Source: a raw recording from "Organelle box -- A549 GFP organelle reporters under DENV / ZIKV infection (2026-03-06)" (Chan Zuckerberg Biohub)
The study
Live A549 human lung adenocarcinoma cells, each well carrying one GFP-tagged organelle marker (MAP4, TOMM70, VPS35, ATG101, ATP1B3 or PEX3), were imaged in 3D every 6 hours on a spinning-disk confocal in two uninfected wells, a Dengue-infected well and a Zika-infected well.

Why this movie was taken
It is one of 9 fields with the TOMM70 marker in the Zika well (D2), part of a collection for comparing organelles across conditions; it was not chosen for what it shows. Left panel: GFP-TOMM70, marking the mitochondrial outer membrane, as a maximum projection that may not span the cells' whole depth (gamma 0.7; the brightest parts can saturate). Right panel: label-free phase of the same field, one plane. Four frames, at 0, 6, 12 and 18 h after the first; filming began a few hours after virus was added, exact delay and dose not given. Scale 0.353 µm per pixel. No channel reports which cells are infected. Cells can move, divide or detach unseen between frames; bleaching, drift and focus are not corrected. Fields of one well may overlap and are not independent replicates.

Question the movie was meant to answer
Do the mitochondria and the cells' appearance change over 18 h in a Zika-exposed well, and if so, how?

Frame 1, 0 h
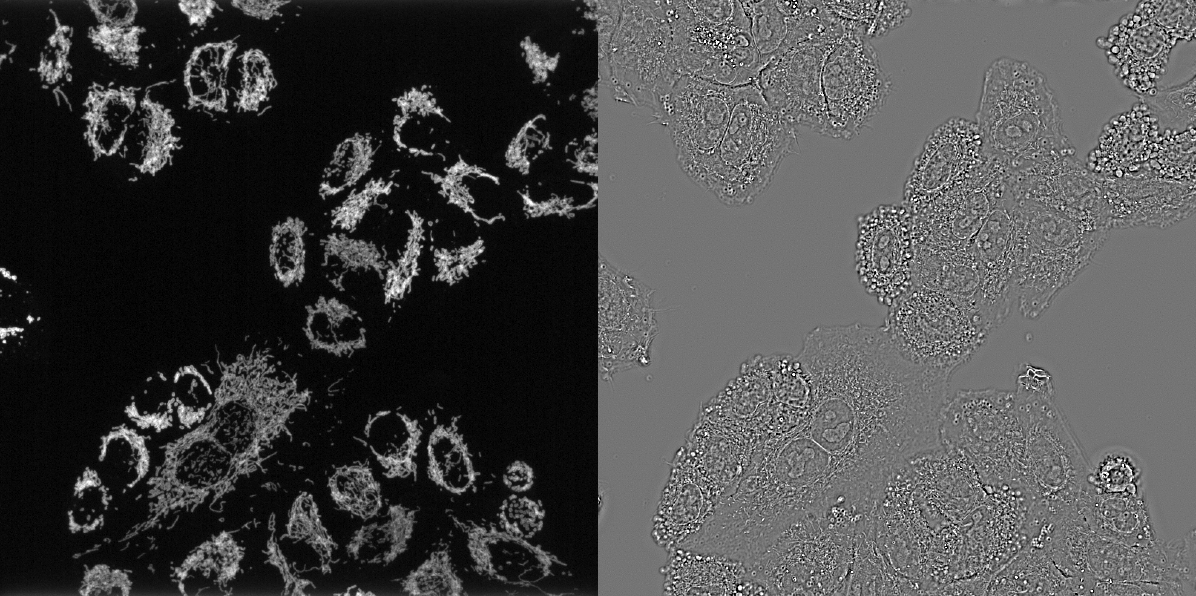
These are A549 lung epithelial cells, growing in flat, adherent islands and carrying GFP on TOMM70, an outer-membrane receptor that helps import proteins into mitochondria. Mitochondria normally travel along microtubules and keep fusing and dividing, so their shape reflects both that balance and cell health. In other work, Zika virus replicates on remodelled ER close to the nucleus, and the outer membrane carries MAVS, which relays RIG-I's detection of viral RNA. Flaviviruses have been reported to elongate mitochondria in some settings and fragment them in others; this movie asks which, if either, happens here.

At this point most cells look intact: they are spread, with clear nuclei and nucleoli, and their mitochondria are mainly tubules packed around the nucleus. Two large, very flat neighbours, or one binucleate cell, spread theirs into a wide, dimmer network, with loose threads reaching the periphery. A few cells, including small ones beside that pair, hold shorter, brighter, clumped mitochondria. Many cells, especially at island edges, are crowded with refractile granules, probably lipid droplets or vesicles, and one small cell has rounded up, either to divide or to die.

The population is therefore already mixed hours after virus addition. Without an infection marker, none of this variation can yet be assigned to Zika.

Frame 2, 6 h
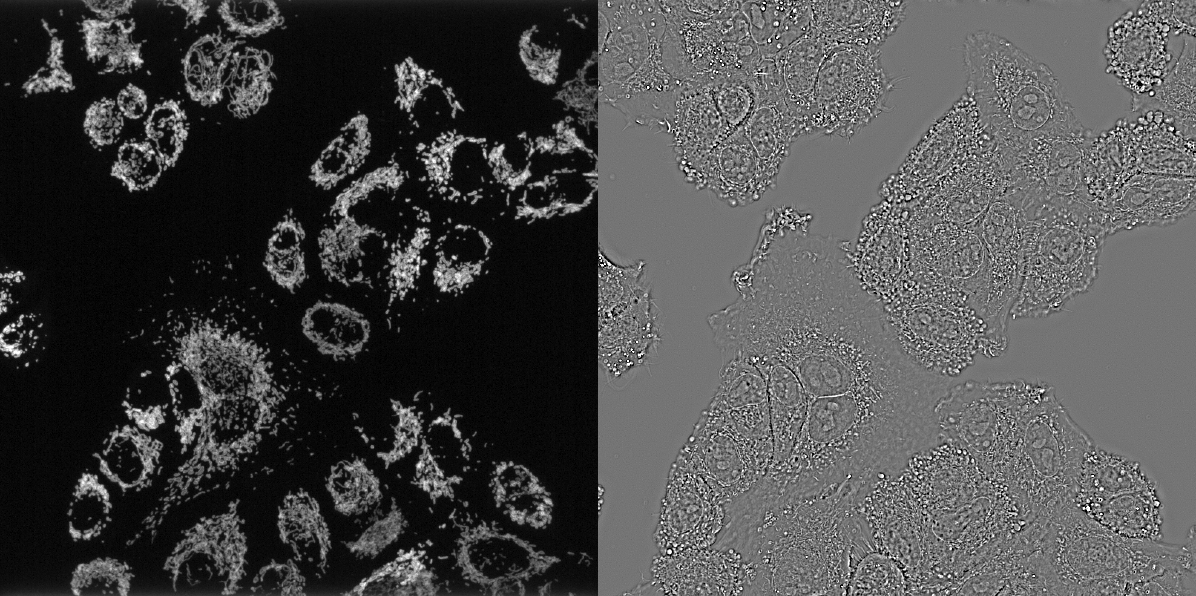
Over these six hours the balance in some cells shifts toward mitochondrial fission. In the central and lower islands more tubules end as short rods and beads, still mostly around the nucleus. The large flat pair's network has broken up at its edges: rods and fragments are scattered through the lamella, and its trailing threads are shortening. Its nuclei look intact, have moved about 18 µm, and a broad lamella reaches into the gap above, so these cells are spread and motile, not visibly dying.

Fragmentation can follow more Drp1-driven cutting or less mitofusin/OPA1-driven fusion, and TOMM70 cannot tell which. In a trophoblast line, Zika shortened mitochondria within hours through Drp1 (PMC10539660). Here the field-wide shift is still small, and uninfected fields over the same interval overlap it, so it cannot yet be called viral.

The response is not uniform: two adjoining upper-island cells, already tubular, keep long, looping filaments, suggesting favoured fusion. Nearby, four nuclei, each with its own mitochondrial cluster, replace two cells, probably through unseen division. Where one cell had rounded up beside a neighbour, two granular, spread cells now lie side by side, so it most likely respread rather than died.

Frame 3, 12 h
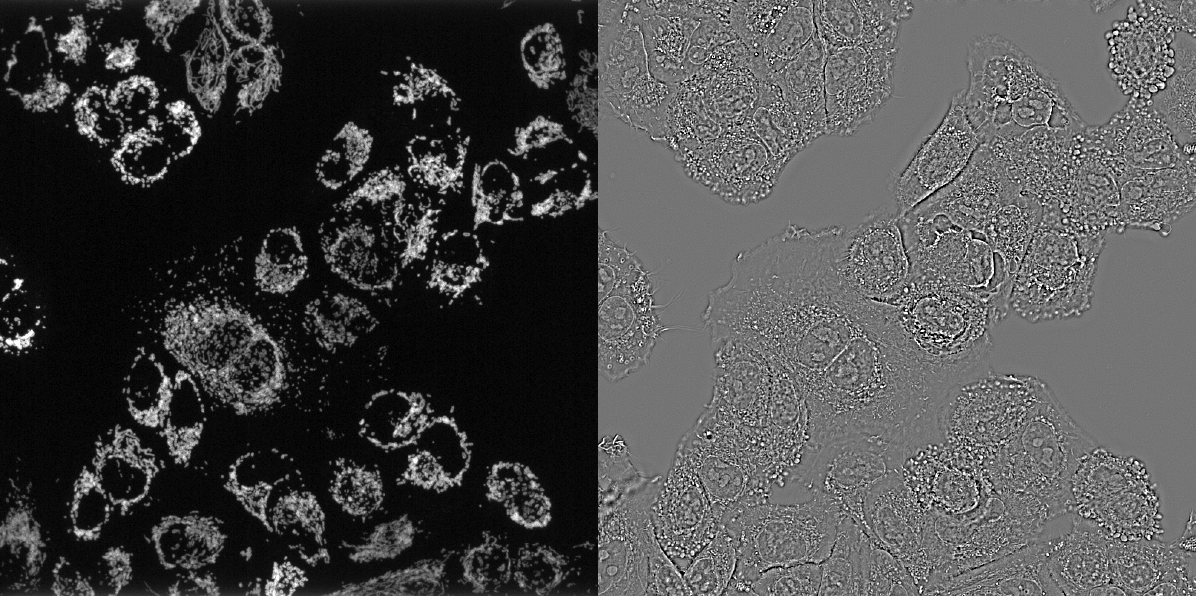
Fission-biased remodelling has advanced: mitochondria carry about a fifth more free ends per length than at 0 h, against under a tenth more in two uninfected fields that keep their tubules. Light exposure alone is therefore an unlikely cause, though another Zika field shows only a small change.

Gathering is clear in the large flat pair. The trailing network has gone, the outermost mitochondria lie about 25 µm from the nuclei instead of nearly 50, and short rods and beads crowd around both, leaving sparse fragments in the lamella. One continuous mitochondrial envelope encloses both nuclei, favouring one binucleate cell, though a fine line still separates them. Dynein-biased transport or retraction of the trailing edge would explain this. Several neighbours also heap mitochondria beside the nucleus, but they did so at 0 h and uninfected cells do too; across the field, mitochondria still occupy the same share of cell area. The central cell's compact ring has broken into loose, dimmer pieces.

In the central island, curved outlines now bound smooth, granule-free pockets, some hugging a nucleus. They could be vacuoles, folds or gaps under overlapping neighbours. Most cells stay attached and spread, and the filament-bearing upper-island cells remain tubular, so the response is still cell-specific.

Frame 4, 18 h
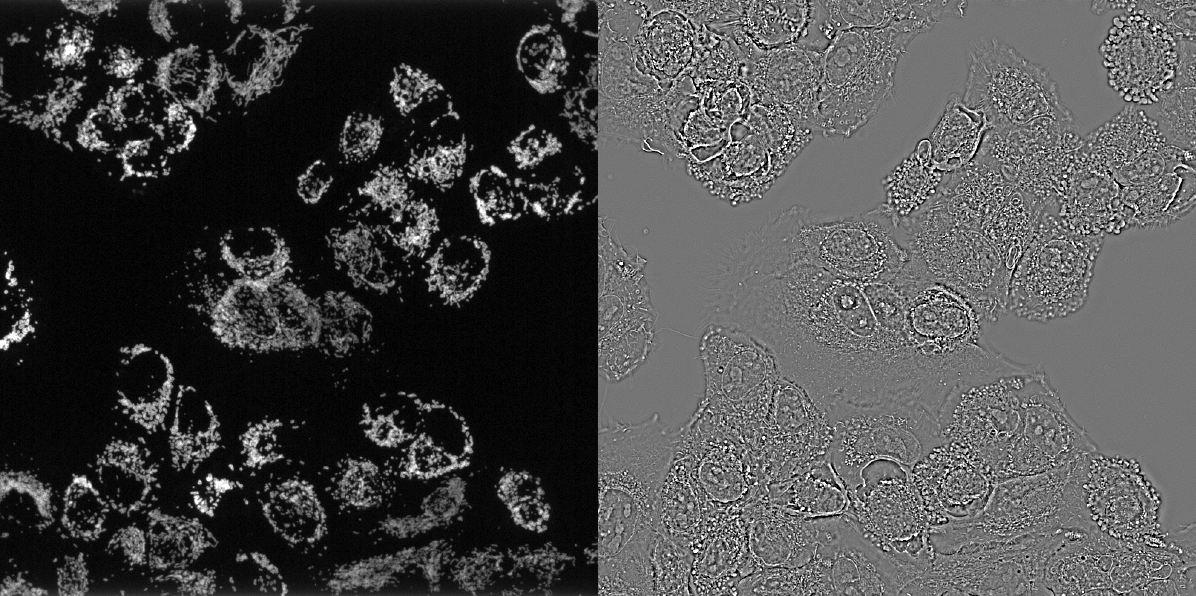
Fission-biased remodelling reaches cells that had resisted it. In the lower-left island, a cell that kept linked tubules above its nucleus now holds separate short rods and beads, and mitochondria elsewhere in the lower cells shorten further, while the central island, already fragmented, changes little. One upper-island cell still keeps long filaments; its neighbour's are shorter.

The binucleate cell's nuclei and mitochondrial envelope have moved together by about 20 µm, wedging between the cell above and the dim central cell beside it, while its lamella stays spread, so it remains motile. In the central island, two small adjoining cells replace one elongated cell, probably through unseen division.

Curved phase outlines have spread. The central-island cells with smooth pockets have lost them, but a neighbour stays ringed, one of the new small cells has gained them, and so have upper-left and lower cells. Zika can vacuolate cells (PMC7697661), but this turnover fits folds, retraction or overlap equally well. An angular, shrunken lower cell with very bright, compact mitochondria is probably stressed.

Overall, mitochondria fragment without widespread death. Uninfected fields keep mainly tubules at this time, so a link to Zika exposure is likelier than light or culture stress, but no marker shows which cells are infected.

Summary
Mitochondria in these A549 cells are reshaped by fusion, fission and transport along microtubules, and TOMM70 on the outer membrane reports the resulting form. At 0 h most cells hold perinuclear tubules, and a large flat cell, probably binucleate, spreads a network into its periphery; a few cells already have clumped mitochondria. By 6 h some tubules have become rods and beads, and the flat cell's edge is fragmenting. By 12 h fragmentation is wider, and the flat cell has drawn its mitochondria in around both nuclei; elsewhere, one-sided heaps were present from the start. By 18 h fragmentation reaches cells that had kept linked tubules, while at least one upper-island cell retains long filaments. Less fusion, more Drp1-driven fission or both would produce this, with retrograde transport or edge retraction probably explaining the flat cell's gathering. Most cells stay attached and spread; some have probably divided between frames. The population is therefore fragmenting its mitochondria without widespread death.

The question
Partly answered. Mitochondria do change: tubules predominate at 0 h, and free mitochondrial ends per length rise by about 10% at 6 h, 22% at 12 h and 26% at 18 h. Two other fields of the Zika well rise by 13 and 28% at 18 h; three fields from two uninfected wells, filmed the same way, rise by 0 to 12% and look mainly tubular. The difference is not clear at 6 h. Signal and sharpness do not fall, so bleaching or defocus is an unlikely cause. Light or ordinary culture stress is therefore a poor explanation, and the change is associated with the Zika well. It is not shown to be caused by infection: there is one Zika well, no channel identifies infected cells, and occasional uninfected cells fragment too. One-sided mitochondrial clustering is not distinctive, since uninfected cells show it. Cell appearance changes less: curved phase outlines increase here at 12 and 18 h, less consistently in the other Zika fields. Survival fits other work, in which Zika-infected A549 cells with intact RIG-I kept their confluence for days (PMC7349056).

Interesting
1. Two adjoining upper-island cells keep long filaments as others fragment; at least one keeps them at 18 h. They may be uninfected, differently stressed or sisters sharing a fusion-biased state. The divergence is fairly certain, its cause unknown. Staining for viral NS3 or dsRNA after imaging, with lineage tracking, would test this.

2. The flat cell's outer network fragments by 6 h, as its outermost mitochondria begin to draw in, from nearly 50 µm from the nuclei at 0 h to about 40 and then 25 µm at 12 h. Fission may free mitochondria for inward transport, or the trailing edge may simply retract as the cell moves. The retreat is fairly certain in this one cell, the order of fission and transport is not. Faster imaging with Drp1 or dynein inhibition would test dependence.

3. Curved phase outlines bound smooth pockets lacking mitochondria, in central-island cells at 12 h and in other cells by 18 h; some pockets vanish within six hours. They could be vacuoles, folds or gaps under overlapping cells; confidence in vacuoles is low, and uninfected fields also show strong outlines around rounded cells. Phase z-stacks with ER and plasma-membrane markers would distinguish them.

